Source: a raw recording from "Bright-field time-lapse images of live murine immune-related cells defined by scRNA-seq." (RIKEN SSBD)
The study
The depositors filmed single live mouse cells in bright field, then isolated each with an automated cell picker and profiled it by single-cell RNA sequencing, which gave its type. One set covers three cell lines (T cell, leukemia, hematopoietic progenitor); the other covers primary peripheral blood mononuclear cells (CD4+ T, CD8+ T and B cells).

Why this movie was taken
It is one recording of many in the blood-cell set, made to pair a live cell's images with its sequenced type; it was not chosen for an event. It shows one primary CD4+ T cell. No treatment, stimulus or control is recorded; medium, temperature and substrate are unknown. Greyscale transmitted light, Nikon Ti2-E inverted microscope, 20x objective, one focal plane, no reporter: brightness is optical contrast and depends on focus. 30 frames, 1 min apart, 0 to 29 min. The field is a 32 x 32 µm crop, enlarged 4x to 0.08 µm per pixel, with fixed contrast and no frames dropped or averaged. The crop appears re-centred on the cell in each frame (inferred), so travel across the dish cannot be read.

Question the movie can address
What do the outline, size, internal texture and surroundings of this cell look like over 29 min, and do they change?

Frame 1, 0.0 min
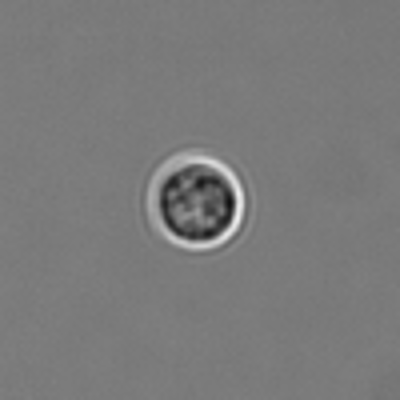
This is a single primary mouse CD4+ T cell, a helper lymphocyte that normally circulates in a quiescent state until its T cell receptor meets peptide on MHC class II. In such resting cells, a nucleus packed with condensed chromatin fills most of the volume, leaving a thin shell of cytoplasm with a few mitochondria and a cortex of actin beneath a membrane folded into microvilli. Chemokine or receptor signals can break that symmetry within minutes, giving a leading edge and a trailing uropod; full activation enlarges the cell over many hours. With no stimulus recorded, the movie asks only whether this cell holds its shape and internal texture over 29 min, before sequencing assigns its type.

The cell is now rounded and unpolarised, with a smooth, unbroken outline about 6–7.5 µm across, depending on how much of the bright refractive rim is counted, which fits a small resting lymphocyte. It touches no neighbour and shows no uropod or blebs. Its mottled interior probably combines clumped chromatin with overlying organelles, which bright field cannot separate. Along one flank the rim is broader and fainter; this could be a thin cytoplasmic crescent or early protrusion, or merely uneven refraction, and later frames may decide.

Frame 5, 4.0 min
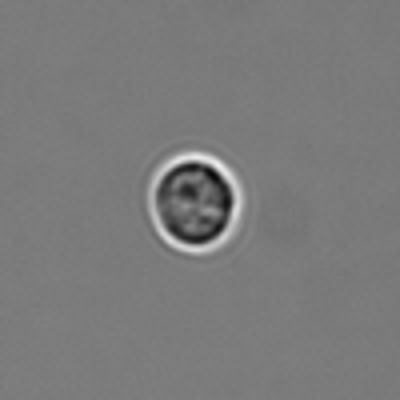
The cell remains a small, unpolarised lymphocyte, but its margin is active or the whole cell is turning. The pale crescent at its edge moves to nearly the opposite flank within the first minute, widening to about 1.5 µm with a doubled edge, then shrinks at 2 min and has largely gone by 3–4 min. That switch argues against a fixed lighting asymmetry and favours a thin fold or shallow protrusion of the cell margin.

One possibility is that cortical actin, briefly assembling on one side and then the other, makes weak protrusions that never settle into a stable front. A loosely attached cell could also roll, carrying one crescent around, and it is moving: it travels about 17 µm in 4 min relative to the faint background pattern. However, the interior mottling matches best, tentatively, after in-plane turns of about 40° in the first minute and 20° in the second. The second turn could carry the crescent along; the first falls far short of the half-circle the crescent covers, which leans toward a change in the margin itself. The texture changes give no evidence of chromatin remodelling, because turning or a focus shift could also make them. By 4 min the cell is slightly oval, within its minute-to-minute variation, with no sustained growth, uropod or blebbing.

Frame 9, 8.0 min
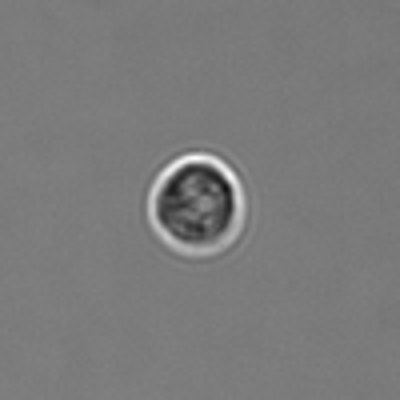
The T cell keeps reshaping its margin without settling on a front. The thin crescent, nearly gone at 4 min, is back at 5 min as a pale border on both flanks, strongest on one. It lies on roughly the opposite side at 6 min, a little over 1 µm wide. At 7 min it lingers weakly there while the border also widens on another side and the whole interior loses contrast, probably from a focus shift. By 8 min it has moved again, and the cell is slightly angular. The interior keeps its arrangement between 4 and 5 min, so the two pale flanks appeared without the cell visibly turning. That favours a change in the margin itself, perhaps weak actin-driven protrusions, at least in that minute, although a focus shift could add to it.

The cell is also travelling. Two faint out-of-focus smudges keep the same spacing and slide past together with the fine background pattern, so relative to that pattern the cell moves about 25 µm in these 4 min, always in the same general direction. Other cells in this dataset, including a B cell, drift the same general way, so passive carriage by fluid or a moving stage is more likely than crawling. Moving 8 µm from 4 to 5 min with its interior unchanged, the cell was probably carried or slid rather than rolled. The outline stays unbroken and about the same size, with no uropod or lasting polarity.

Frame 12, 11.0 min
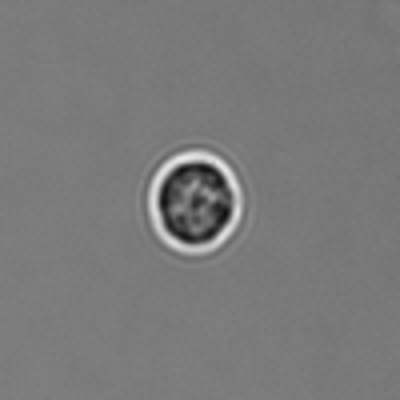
The T cell still fails to commit to a front: its pale margin keeps changing sides, then becomes nearly even all round. The broad, faint border seen on one flank at 8 min gives way by 9 min to a wider border on roughly the opposite side. By 10 min the rim is broader on another flank, and at 11 min it is fairly uniform around a slightly oval body, with one flank a little flattened. A front driven by sustained actin assembly should hold its side for several minutes, so stable polarisation looks unlikely here. Brief cortical protrusions and a tumbling cell with a cytoplasmic cap both remain possible. The cell keeps travelling, by about 7–8 µm each minute relative to the background pattern, which is far enough for rolling if it does not slip, but no interior landmark can be followed to show that it does.

The dark body still measures about 6 µm across, or roughly 8 µm with the whole bright rim, with no clear growth, uropod or blebbing. The mottled interior rearranges again and its dark border sharpens, but a change of focus or orientation could do this without any movement of chromatin.

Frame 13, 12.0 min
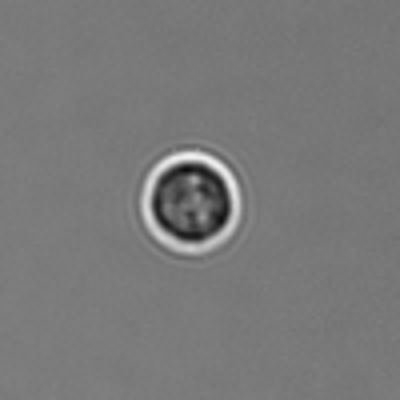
The T cell relaxes from a slight oval to an almost perfect circle, with no sign of a front. At 11 min its dark body was about 5.9 by 6.6 µm; now it is about 6.3 by 6.4 µm, and the flattened flank has filled out. The projected area changes by only a few percent, within measurement error, so the cell is rounding, not growing. An evenly tensed actomyosin cortex would pull a weakly attached cell toward a sphere once a local protrusion or dent relaxes. A slightly elongated cell turning to be seen more end-on would look the same.

The pale rim now has nearly equal width all round, so for two frames no crescent has been evident: either protrusions have paused or a cytoplasmic cap lies above or below the nucleus. The interior mottling has rearranged again and lost contrast, which turning or a focus shift could explain.

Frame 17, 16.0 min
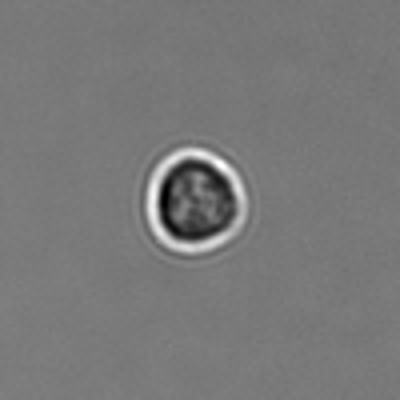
The T cell's roundness does not last: it alternates between near-round and slightly angular outlines, which suggests a cortex under small, shifting loads rather than one settled at rest. It flattens a little at 13 min, is nearly circular again by 15 min, and within the next minute becomes a blunt, rounded triangle, with straighter flanks meeting at one soft corner. The dark border is weakest at that corner, so the cell may be thinner there or bulging slightly in or out of focus. Local actin assembly, or uneven actomyosin tension flattening the neighbouring flanks, could shape it. Turning alone would suffice only if the cell is already irregular in three dimensions.

The corner is present in only one frame, so it cannot yet be called a leading edge. The dark body still spans about 6.2 by 6.7 µm, giving no clear growth, and there is no bleb or uropod. The mottling changes every minute, still consistent with turning or focus shifts.

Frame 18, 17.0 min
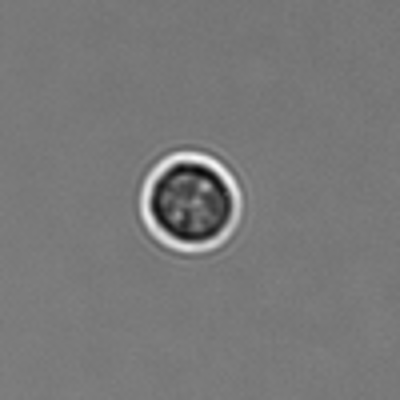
The T cell loses its soft corner within a minute and returns to a near-circle, so the corner was not the start of a lasting leading edge. Its dark border closes almost evenly around the former corner, and the body, about 6.5 by 6.1 µm, has changed shape or orientation rather than grown. Cortical tension probably pulled a brief bulge back in; naive T cells expelled from a micropipette round up again in 1–2 min [PMC10225623], so the speed fits. The cell moved only about 2 µm relative to the background in this minute, which makes a large roll along the dish unlikely. A slightly irregular cell turning the corner out of view without travelling would still look the same, and the wholly rearranged interior leaves that open.

Several compact bright spots now stand out inside. They could be chromatin-poor gaps between the condensed clumps typical of mouse nuclei, or overlying organelles; a focus change could also have brought them out.

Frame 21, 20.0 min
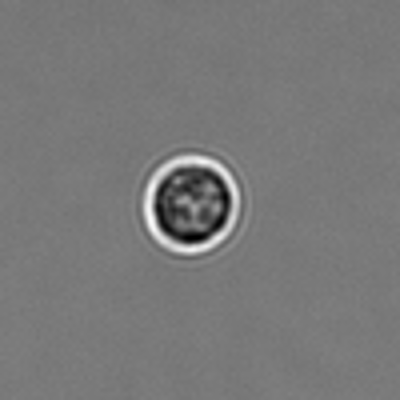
The T cell spends these three minutes in a quiet, rounded state, with neither the soft corner nor the pale crescents returning. Its outline is almost perfectly circular at 18 min and very slightly oval, about 6.1 by 6.3 µm, by 20 min, close to its size at 12 min, so there is no measurable growth or shrinkage. Cortical tension probably outweighs local protrusion now, though a cytoplasmic cap lying above or below the nucleus would also be hidden. The cell's rim and dark border have also gained contrast since the first ten minutes, so a changed focus or height may hide faint crescents. The flank that carried the corner stays slightly dimmer throughout, so its dimness is probably optical.

From 17 to 18 min the cell stays in place relative to the background, moving less than 0.5 µm, and rim contrast hardly changes, yet the mottling rearranges as completely as in other minutes. Rolling along the dish therefore cannot explain that rearrangement; spinning on the spot, movement of the nucleus or organelles, or a very small focus shift could. The cell then travels about 8 and 11 µm in the next two minutes, and the interior ends as pale, branching gaps between dark patches.

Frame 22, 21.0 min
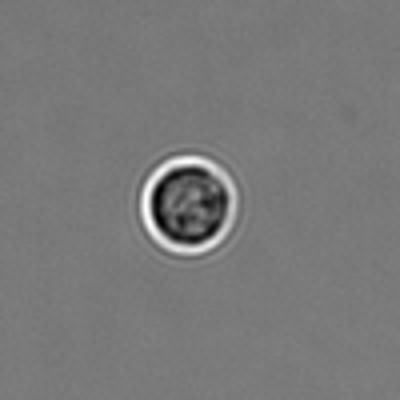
The T cell's quiet, even margin is broken locally, while the cell as a whole stays small and unpolarised. A shallow notch appears on one flank: the dark border is interrupted there, the bright rim kinks slightly inward, and a compact bright spot lies just inside. This could be a small dent or fold in the cortex, or a vesicle or other organelle pressed against the membrane and altering refraction. The dark body still measures about 6.1 by 6.2 µm, so there is no measurable growth or shrinkage, and one frame cannot establish a protrusion.

The cell is also moving quickly, about 12 µm in this minute relative to the background, so it may have turned. A bright peripheral spot and the thickest dark border both appear about a quarter-turn from their 20 min positions, in the same sense, but the rest of the mottling fits that turn no better than chance. The match of two features is therefore not evidence of in-plane turning; rolling about another axis, internal movement or a focus change all remain possible.

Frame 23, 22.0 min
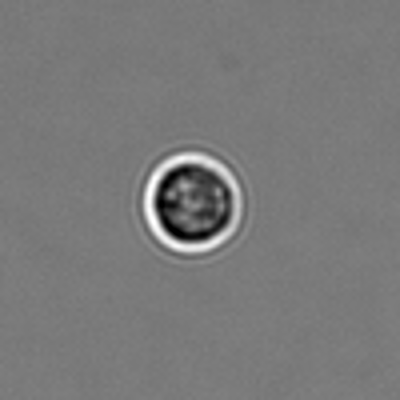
The T cell loses its notch within a minute. The dark border is again continuous across that flank, though thinner, and the flank is slightly straightened. A shallow cortical dent pulled flat by tension would look like this, as would a fold turning out of view. A compact bright spot remains just inside nearly the same part of the margin; if it is the same organelle, its contact with the membrane was not enough to keep the border open.

That spot barely changes angle while the thickest dark border shifts and two new bright spots appear opposite, so no single in-plane turn explains the interior. Rolling about a tilted axis, internal movement or refocusing could each contribute. The cell again moves about 10 µm relative to the background, whose fine pattern and one faint smudge shift together. A rounded cell with no front is more likely drifting, sliding or rolling at that speed than crawling. The body, about 6.0 by 6.3 µm, has not grown.

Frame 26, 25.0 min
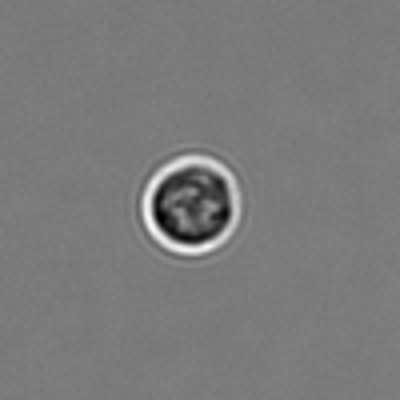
The T cell keeps one flank flattened for several minutes instead of rounding up at once. The side already slightly straight at 22 min becomes clearly straighter by 24 min, and by 25 min its flattened stretch has shifted along the margin and meets a blunt corner where the dark border fades. Uneven cortical tension, or a thin cytoplasmic margin not filled by the nucleus, could produce this; without extension beyond the body it is not a leading edge. The dark body is still about 6.1 by 6.2 µm, so growth remains undetectable.

The cell moves about 9, 5 and 9 µm in the three minutes relative to the background pattern. In the first of these it could have rolled roughly a third to half a turn without slipping, yet much of the interior keeps its place: a compact spot stays inside the flattened flank to 23 min, and another near the opposite margin persists to 24 min. The cell was therefore probably carried or slid, not rolled, in that minute. By 25 min the interior is rearranged into branching pale gaps, so later turning or refocusing remains possible.

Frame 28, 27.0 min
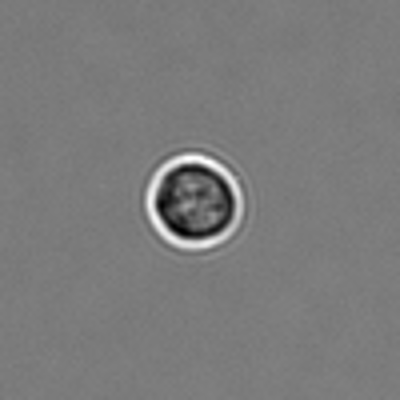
The T cell makes its margin briefly more uneven, then smooths it again, so the faded corner seen at 25 min does not become a front. At 26 min that side carries a low, broad bulge, bounded on one side by a small inward kink in the bright rim, and the dark border there is thin and broken. By 27 min the border is continuous and dark, a straight flank replaces the bulge, and a new blunt corner lies roughly opposite.

Weak actin assembly lifting a shallow cytoplasmic bulge, then cortical tension flattening it, would fit this sequence. So would an irregular cell turning, since the switch of corners and the rearranged, lower-contrast interior both happen within one minute; a small focus change could also sharpen the border. The dark body is about 6.0 by 6.1 µm, within measurement error of before, with no bleb detaching, uropod or growth. The cell therefore still shows passing cortical irregularity, not polarisation.

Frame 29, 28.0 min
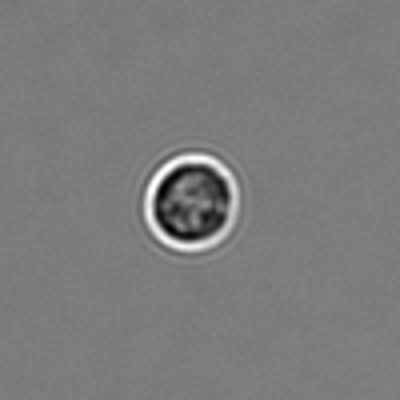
The T cell loosens its margin again on the side that had smoothed a minute ago, while the rest of its outline rounds up. The straight flank of 27 min now carries a small inward kink in the bright rim. About 2.5 µm further along, the dark border fades beside a pale spot just inside the edge. The blunt corner opposite has disappeared into an even curve.

A kink and a weak border were also present on this half of the cell at 26 min, but the weak border then lay about 70° away, so this is not clearly the same spot reopening. The rim has also looked dimmer near this flank for many minutes, whatever the shape, so part of the fading may be optical. A slack, cytoplasm-rich region where weak protrusion and cortical tension alternate is possible, as is an irregular cell rocking back and forth, and a vesicle or other organelle beneath the membrane could account for the pale spot. The interior regains contrast in a new arrangement, so turning or refocusing remains possible. The dark body is still about 6.1 µm across, with no measurable growth, protrusion beyond the body or uropod.

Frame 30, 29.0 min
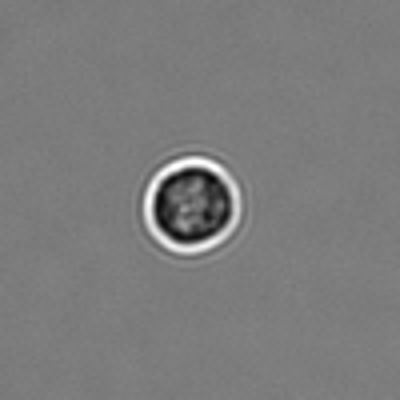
The T cell closes its loosened margin in the last minute, ending as it began: small, rounded and unpolarised. The kink seen at 28 min has smoothed out and the dark border is continuous outside the pale spot, while the cell flattens slightly on other flanks. That spot and a dark patch beside it keep nearly the same places although the cell moves about 9 µm relative to the background. It was therefore probably carried or slid rather than rolled far, and local cortical smoothing over an organelle that stays put would fit. The border and rim are marginally thicker, so a small focus shift may contribute, and the rest of the interior has changed.

The dark body, about 6.1 by 5.9 µm, has not grown measurably over 29 min. The movie shows passing crescents, corners and dents but no lasting front, uropod, detached bleb or neighbour contact. This fits a resting lymphocyte, although bright field cannot prove quiescence or separate weak cortical activity from turning.

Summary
A resting CD4+ T cell is thought to stay round because a tensed actomyosin cortex encloses a nucleus that nearly fills it; chemokine or receptor signals can break that symmetry. This cell never visibly committed to a front. From 0 to 10 min a pale crescent, up to about 1.5 µm wide, appeared on one flank, faded by 3–4 min, then returned on changing sides. At 5 min it reappeared while the interior kept its arrangement, which favours a change in the margin over turning, at least then. By 12 min the margin was even and the cell nearly circular. Afterwards it made only small departures: a soft corner at 16 min, a notch at 21 min, a flattened flank at 22–25 min, a low bulge at 26 min and a kink at 28 min. The corner, notch, bulge and kink each smoothed within about a minute; naive T cells deformed in a micropipette round up in 1–2 min [PMC10225623], so cortical tension could do this. Throughout, the cell was displaced relative to the faint background pattern: about 190 µm in all, nearly straight, slowing almost to a stop at 17–18 min and then averaging about 9 µm/min. Three other cells from the set, including a B cell, drift the same general way, so passive drift or stage movement is likelier than crawling.

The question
The movie answers it partly. The outline is clear: round to slightly oval or angular throughout, with crescents at 0–2 and 5–10 min and brief irregularities at 16, 21 and 22–28 min, but no uropod, detached bleb or lasting front. The cell does not grow; the dark body is about 6 µm across at 0 and 29 min, about 7.7 µm with the rim. The rim and dark border gain contrast steadily, by roughly a third between the first and last ten minutes, as they also do in another CD4+ T cell from the same plate, so a change in focus or height runs under the whole record. Texture clearly changes (compare 11, 20, 25 and 29 min), but its cause is unresolved because one focal plane mixes chromatin, organelles, turning and focus. No neighbour enters the field; only faint smudges pass, two at 0–7 min and one at 21–24 min, moving with the background pattern. Quiescence, activation and cell type cannot be read from these images.

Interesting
1. The pale crescents stop after about 10 min, and the outline itself becomes steadier only after about 17 min. The cell may be settling, losing weak protrusive activity, or hiding a cytoplasmic cap above or below the nucleus; the rising contrast means that a focus change could also hide crescents. I am fairly sure of the change, unsure of the cause. Actin-reporter z-stacks, with and without latrunculin, would separate these.

2. Several late irregularities (21, 25, 26 and 28 min) fall on the same half of the cell. A slack, cytoplasm-rich region could alternate between weak protrusion and contraction, or an irregular cell could rock. Confidence is low: their exact positions differ, and the rim looks dimmer near that side whatever the shape. Imaging actin and myosin with a membrane label, plus a myosin inhibitor, would test it; surface beads would reveal rocking.

3. The interior's rearrangement does not follow the cell's travel. It is as complete at 17–18 min, when the cell barely moves, as in most other minutes, yet the pattern persists at 4–5 and 22–23 min, when the cell moves 8–9 µm. Rolling along the dish is therefore not a sufficient cause. The cell or its nucleus might spin, organelles might move past static chromatin, or small focus shifts might sample different layers. A B cell from the set also loses its pattern from minute to minute, so this is not special to this cell. DNA and mitochondrial dyes, surface beads, several focal planes and intervals of a few seconds would distinguish these; fixed cells would expose focus drift.

